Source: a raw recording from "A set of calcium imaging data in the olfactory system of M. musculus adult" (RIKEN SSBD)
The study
Two-photon GCaMP imaging of the olfactory system in living adult mice, from sensory neurons to mitral/tufted cells, comparing activity during nasal airflow and during odors at several dilutions.

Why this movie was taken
It is one trial of a concentration series with amyl acetate and ethyl hexanoate; here the label indicates ethyl hexanoate 1:900. The mouse is tracheotomized, with artificial sniffing at one cycle per 0.6 s (inferred). GCaMP3 (brighter when calcium rises) reports mitral/tufted cells, probably dendrites in glomeruli (inferred). Both panels show the same 509 x 24 µm strip, 0.66 µm per pixel, enlarged 3x. Top: gray fluorescence, lightly smoothed. Bottom: dF/F against the mean of 48-53 s, 4 µm blur; black no change, red +30%, yellow +80%, white +150% or more, blue -25%, cyan -50%. The 207 frames, 0.106 s apart, each average 3 scans and cover 48.0-69.8 s of a 73 s recording. Odor times are not recorded; onset near 55 s is inferred from other trials and unconfirmed here. Motion, bleaching and detector offset are uncorrected.

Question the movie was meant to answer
Does fluorescence in this strip change around the presumed odor time or with the sniff cycle, and if so, where and when?

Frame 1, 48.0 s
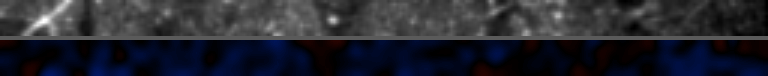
The strip crosses the input layer of a living mouse's olfactory bulb, where mitral and tufted cells probably spread their dendritic tufts inside glomeruli. GCaMP3 in these cells gives the fine, grainy neuropil along the strip; a bright oblique process near one end is probably a thicker dendrite, and the dark gaps may be vessels or borders between glomeruli.

In each glomerulus, sensory axons carrying one type of odorant receptor release glutamate onto these dendrites. Depolarization opens calcium channels, and GCaMP3 brightens, lagging the spikes by a few hundred milliseconds. Local interneurons inhibit the same cells, so an odor can lower calcium as well as raise it. In other work, airflow alone also drives sensory neurons, which are partly mechanosensitive, so output cells can follow the sniff without odor. Here the tracheotomy lets a pump set that rhythm, and the trial asks what dilute ethyl hexanoate adds to it.

For now the dendrites are near rest, before the presumed odor. Calcium signal sits slightly below the baseline mean across most of the strip, with only faint, scattered patches above it and no glomerulus-sized domain standing out. This broad, shallow dip could be a low point of the sniff cycle, but a single frame cannot separate that from slight tissue movement or noise.

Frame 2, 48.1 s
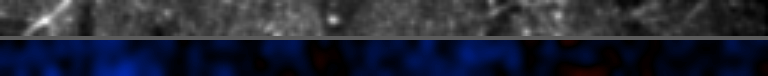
The mitral/tufted dendrites remain in the quiet pre-odor state, and their shallow calcium dip now looks a little deeper and more continuous. GCaMP3 falls further below its baseline mean in the neuropil beside the oblique process and along a stretch near the middle of the strip, while most of the faint above-baseline patches fade. Those that remain are weak and smaller than a glomerulus.

One interval spans about a sixth of the 0.6 s artificial sniff. If the dip belongs to that rhythm, the dendrites may be between airflow-driven bouts of sensory input, with calcium being pumped out and GCaMP3 releasing its calcium. Because the drop crosses most of the strip rather than one glomerulus, slight movement in depth or noise could also produce it, and its size is close to frame-to-frame flicker. A rebound over the next few frames, repeated every 0.6 s, would favor the sniff, although pump-locked tissue movement could repeat too.

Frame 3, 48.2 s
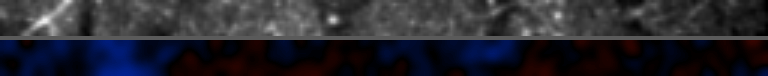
The dendrites' shallow calcium dip is now partly reversing, but unevenly. GCaMP3 returns to its baseline mean or slightly above it in the neuropil between the oblique process and the mid-strip bright spot, and in patches toward the far end. The neuropil just beyond the dark gap next to the oblique process stays low, and a weaker low stretch persists past the middle.

This is the direction expected if airflow is starting to drive sensory axons again, with glutamate depolarizing some tufts before or more strongly than others. Glomeruli in other work differ in how strongly and at what phase they follow the sniff, so a patchy rebound is plausible. The rise is still faint and within flicker, however, and the persistent low region borders a dark gap, where a small tissue shift would readily alter dF/F. The uneven recovery argues against a purely uniform brightness change, but one partial rebound does not establish a sniff rhythm.

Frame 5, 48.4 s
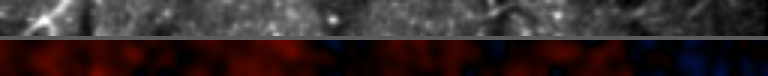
Calcium now appears to rise across most of the mitral/tufted dendrites, extending the partial rebound into a broad one. GCaMP3 first climbs above its mean around the oblique process and through much of the middle. The neuropil just beyond the dark gap lags by about one frame, then swings from clearly low to slightly high, while the far end slips below its mean.

Low to high took roughly 0.3 s, about half an artificial sniff, which fits airflow-driven sensory axons releasing glutamate onto many glomeruli together. The lagging stretch and the opposing far end could be tufts with different sniff phases or stronger local inhibition. The rise is still modest, though, and a side branch of the oblique process sharpens as it happens, so a small tilt or focal shift of the bulb, perhaps pump-locked, could also brighten one end and dim the other. A fall back over the next 0.3 s would support a cycle, but not its neural origin.

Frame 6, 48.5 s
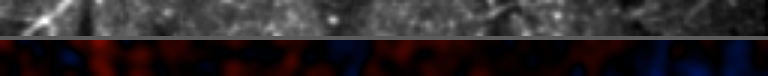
The broad calcium rise in the mitral/tufted dendrites is already subsiding, but not everywhere at once. GCaMP3 falls back to about its baseline mean around the oblique process and through much of the neuropil before the mid-strip bright spot, and dips below it beside that spot. The stretch just beyond the dark gap, which lagged on the way up, instead becomes the highest part of the strip, while the far end stays low.

A low, a high and a return to the mean within about 0.4 s suit a 0.6 s cycle, and the late stretch could be a tuft driven at a later sniff phase. Around the oblique process calcium signal loses about 7% in one frame. That is quick but not beyond the indicator: in beating heart cells GCaMP3 decays in roughly 0.2 s [PMC4630588], so a shallow sniff-locked ripple can show through. The side branch of the oblique process dims as well. A small focal shift would do that, but so would calcium leaving the branch itself, and the tissue does not slide sideways measurably. No glomerulus clearly stands out as a responding unit.

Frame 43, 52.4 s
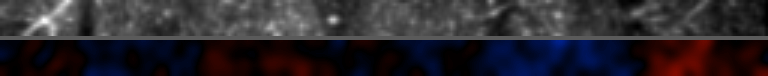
The dendrites still show no odor-like response before the presumed onset, but their sniff-length rhythm has kept repeating and their resting pattern has shifted. A stretch past the middle, around a curved process and a bright spot, now stays about 6% below its GCaMP3 mean throughout a cycle, whereas at 48.5 s it sat near or slightly above it. The far end has gone from low to mostly at or above its mean.

Slow inhibition or reduced airflow drive could lower calcium in that stretch. However, its bright spot has dimmed too, while a fine process at the far end looks clearer, so slow drift in depth probably contributes.

Around the oblique process calcium has peaked about every 0.6 s since 48.4 s, swinging roughly 7% either way; the latest swing goes from +12% to -4% within about 0.3 s and has begun to recover. The rhythm is strongest there, weaker in the neuropil past mid-strip, and absent from the compact mid-strip bright spot. It brightens process and neuropil in proportion instead of displacing their edges, and sideways movement stays near 0.1 µm. That favors airflow-driven calcium over pump-locked movement, although a local focal change cannot be excluded because the side branch pulses even more than the main process.

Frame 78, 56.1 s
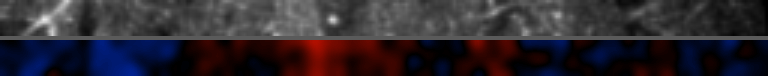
Just after the presumed odor onset the dendrites break out of their sniff rhythm, although no glomerulus yet shows a clear excitatory response. Around the oblique process calcium falls from about 55.3 s to roughly 20% below its mean by 55.9 s, and the peak expected near 55.6 s is missing; by 56.1 s it has climbed back to about -5%. The neuropil beyond the dark gap drops by about 10%, while a narrow band beside the mid-strip bright spot rises to about 14%. The stretch past the middle is back near its mean.

Four other trials of this series, with amyl acetate or stronger ethyl hexanoate, show the same dip and band within about a second of 55 s, so stimulus delivery probably causes both. Odor may lower sensory input to these tufts or recruit inhibition. In other work, suppressed mitral/tufted calcium nearly always came with reduced glutamate, giving little evidence for lateral inhibition [PMC8059884]. A change in airflow as the odor valve switches could also quiet mechanosensitive axons; none of these trials is clean air. Sideways movement of about 0.1 µm is too small to create the band, and pump-locked movement should not skip a beat while the pump runs. The side branch fades and returns with the neuropil around it.

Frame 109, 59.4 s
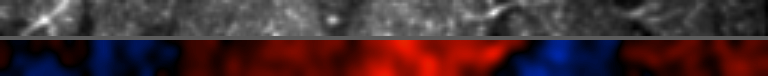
A stretch of mitral/tufted tufts between the mid-strip bright spot and the curved process is now the first candidate excited glomerulus. From about 57.3 s its calcium rises in pulses about one sniff apart, averaging 16% above the mean at 57.4 s, 20% at 58.1 s and 24% at 59.3 s, and the troughs between pulses climb too, from about 1% to 9%. The stretch is about 90 µm long, which is glomerulus-sized. A second group before the mid-strip bright spot joins more weakly, at about 15% from 58.1 s, and has eased to 8% by 59.4 s.

Sensory axons could be releasing more glutamate with each sniff, so that calcium adds up before the last load clears. The rise starts about 2 s after the presumed onset; in other work weakly responsive glomeruli likewise receive slowly growing glutamate input during odor [PMC8059884]. The puncta in the candidate brighten with every pulse, as excited dendrites would.

Just beyond the curved process, calcium stays about 7% below its mean, possibly from less glutamate or from inhibition in a neighboring glomerulus. A bright spot there has dimmed by nearly a third, so a depth change may contribute on that side.

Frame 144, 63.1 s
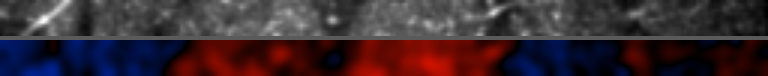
Calcium has just surged through most of the mitral/tufted dendrites at once, then subsided to leave two neighboring groups of tufts raised. Before the surge, the candidate glomerulus pulsed up to about 30% at 60.4 s. At 61.3 s the far end rises first, and by 61.5 s the oblique process has gone from about 3% to 51% and the neuropil beyond the dark gap from about -1% to 40%; the candidate reaches 44% at 61.6 s. The stretch beyond the curved process only returns to its mean, and the mid-strip bright spot barely changes.

In three amyl acetate trials strong odor responses start to collapse at about 61.2 s, and a stronger ethyl hexanoate trial shows this same surge, so it probably marks the end of the odor. Dendrites held down during odor could rebound. In other work some mitral/tufted cells respond to drops in odor concentration [PMC6397952] and some periglomerular-region neurons respond at odor offset [PMC3578271]. A change of airflow at the valve remains possible, but so uneven a pattern does not suit bulk movement.

By 63.1 s the oblique process is again below its mean. The candidate pulses from 31% at 62.8 s down to 16%, and the group before the mid-strip spot stays near 10%, with the border between them near its mean. A fall this fast is within reach of GCaMP3.

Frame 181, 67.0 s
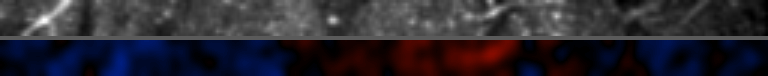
The sustained calcium elevation has ended, and only the candidate glomerulus still rises, briefly, in this late sniff. Its pulses shrank from about 22% at 63.3 and 64.0 s to 10% at 64.6 s and were gone by 64.9 s; the group before the mid-strip bright spot had already returned to its mean by about 64 s. Now GCaMP3 in the candidate climbs from about -4% to 10% within 0.3 s, peaking at 66.9 s and reaching about 17% in spots near the curved process, and is already easing.

Weaker glutamate release would explain the decline. If odor ended near 61.2 s, as the companion trials suggest, the candidate outlasted it by more than 3 s; in other work some glomeruli keep receiving glutamate that returns slowly to baseline after odor [PMC8059884]. Lingering odor could do the same. Adaptation or inhibition of the axon terminals may add to the fall. That the rise returned to baseline argues against a permanent depth shift as its cause.

Around the oblique process calcium still pulses about every 0.6 s, but about a mean roughly 7% lower than before odor. The candidate's puncta brighten with this last rise, as they did with each earlier pulse, so they do not by themselves show movement.

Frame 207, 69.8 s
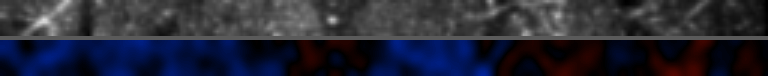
The candidate glomerulus has lost its calcium elevation: GCaMP3 there now stays about 3-8% below its mean for a whole sniff-length cycle, and its puncta have faded with it. Odor removal, adaptation or inhibition could leave less glutamate release than before the odor; slow drift or bleaching could produce a loss this small.

Just beyond the curved process, a neighboring stretch of tufts about 70 µm long peaks early in the cycle at an average of about 9% above its mean, up to 16% in places, then falls to near the mean within about 0.3 s. Similar brief rises of 10-12% crossed this stretch at 50.3 and 53.7 s, before the presumed odor, so late excitation or rebound from inhibition is not needed. Its bright spot brightens by about a quarter at the same moment, so spontaneous activity and a brief depth change both remain possible.

The oblique process and adjoining neuropil stay low, dipping to about -16% as the side branch fades and recovering as it returns; the sniff rhythm persists on a lowered baseline. Overall, the pulsed rise in the candidate from about 57.3 to 64.8 s is the best candidate odor response, and the surge at 61.3-62.5 s the best candidate offset response. Without a clean-air trial, an airflow change cannot be excluded for either.

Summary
Olfactory sensory axons release glutamate onto mitral/tufted dendrites within glomeruli. The resulting calcium entry brightens GCaMP3, while interneurons can restrain both axons and dendrites. Before the presumed odor, calcium pulses about every 0.6 s, most strongly (about 7% either way) around the oblique process and also in the candidate glomerulus.

Near 55.3 s that rhythm breaks: the oblique process falls about 20% below its mean and skips a peak, while a narrow band beside the mid-strip bright spot rises. From about 57.3 s the candidate builds in sniff-spaced pulses, to 24% at 59.3 s and 30% at 60.4 s, and a second group before the bright spot joins more weakly from 58.1 s. At 61.3-61.6 s calcium surges through most of the strip: about 51% at the oblique process, 44% in the candidate and 34% at the far end, but almost nothing beyond the curved process. The surge is largely over by 62.6 s. The candidate keeps pulsing, more and more weakly, to baseline by 64.9 s, apart from one brief 10% rise at 66.9 s. This sequence fits odor drive riding on the sniff rhythm, followed by a response to odor removal.

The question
Yes for both, with limits on cause. Around the presumed odor time, fluorescence drops near the oblique process from about 55.3 s; four companion trials show the same drop within half a second of it, which supports an onset near 55 s. The stretch between the mid-strip bright spot and curved process is raised from about 57.3 to 64.8 s. Amyl acetate strongly excites this same stretch in other trials, so it is very probably a real glomerulus. Amyl acetate responses begin to collapse near 61.2 s, so the surge at 61.3 s probably marks odor offset.

Fluorescence also follows the sniff period. Sideways movement is near 0.1 µm from cycle to cycle, the compact mid-strip bright spot does not pulse, and the rhythm skips a beat near 55.6 s, all of which favors calcium over pump-locked movement. Local focal change cannot be excluded, because the side branch pulses more than the main process. With one trial, no odor trace and no clean-air control, odor cannot be separated from a change in airflow at the valve.

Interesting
1. The candidate's calcium builds over several sniffs, peaks and troughs both rising. Each sniff may add calcium before the last load clears, or glutamate input may itself grow, as in weakly responsive glomeruli elsewhere [PMC8059884]. I am fairly confident in the buildup, less in its cause: ethyl hexanoate at 1:100 gave a later, weaker rise here (about 11% against 20% at 59-61 s). Repeated, shuffled concentrations with glutamate and calcium imaged together would test it.

2. The surge at 61.3 s is largest near the oblique process, where calcium had been lowest after onset, and recurs with ethyl hexanoate 1:100. It could be rebound when odor stops; some mitral/tufted cells elsewhere signal falling concentration [PMC6397952]. Confidence is high that it happens, moderate that it is an odor-offset response. Varying odor duration and switching the valve to clean air would test it.

3. Calcium stays low around the oblique process after onset, and beyond the curved process from about 56.5 to 61 s. Lateral inhibition is one idea, but suppressed mitral/tufted calcium elsewhere usually came with less glutamate [PMC8059884]; drift may add to it beyond the curved process. Confidence in the cause is low. Motion-corrected repeats with clean air, glutamate imaging and local GABA receptor block would separate these.

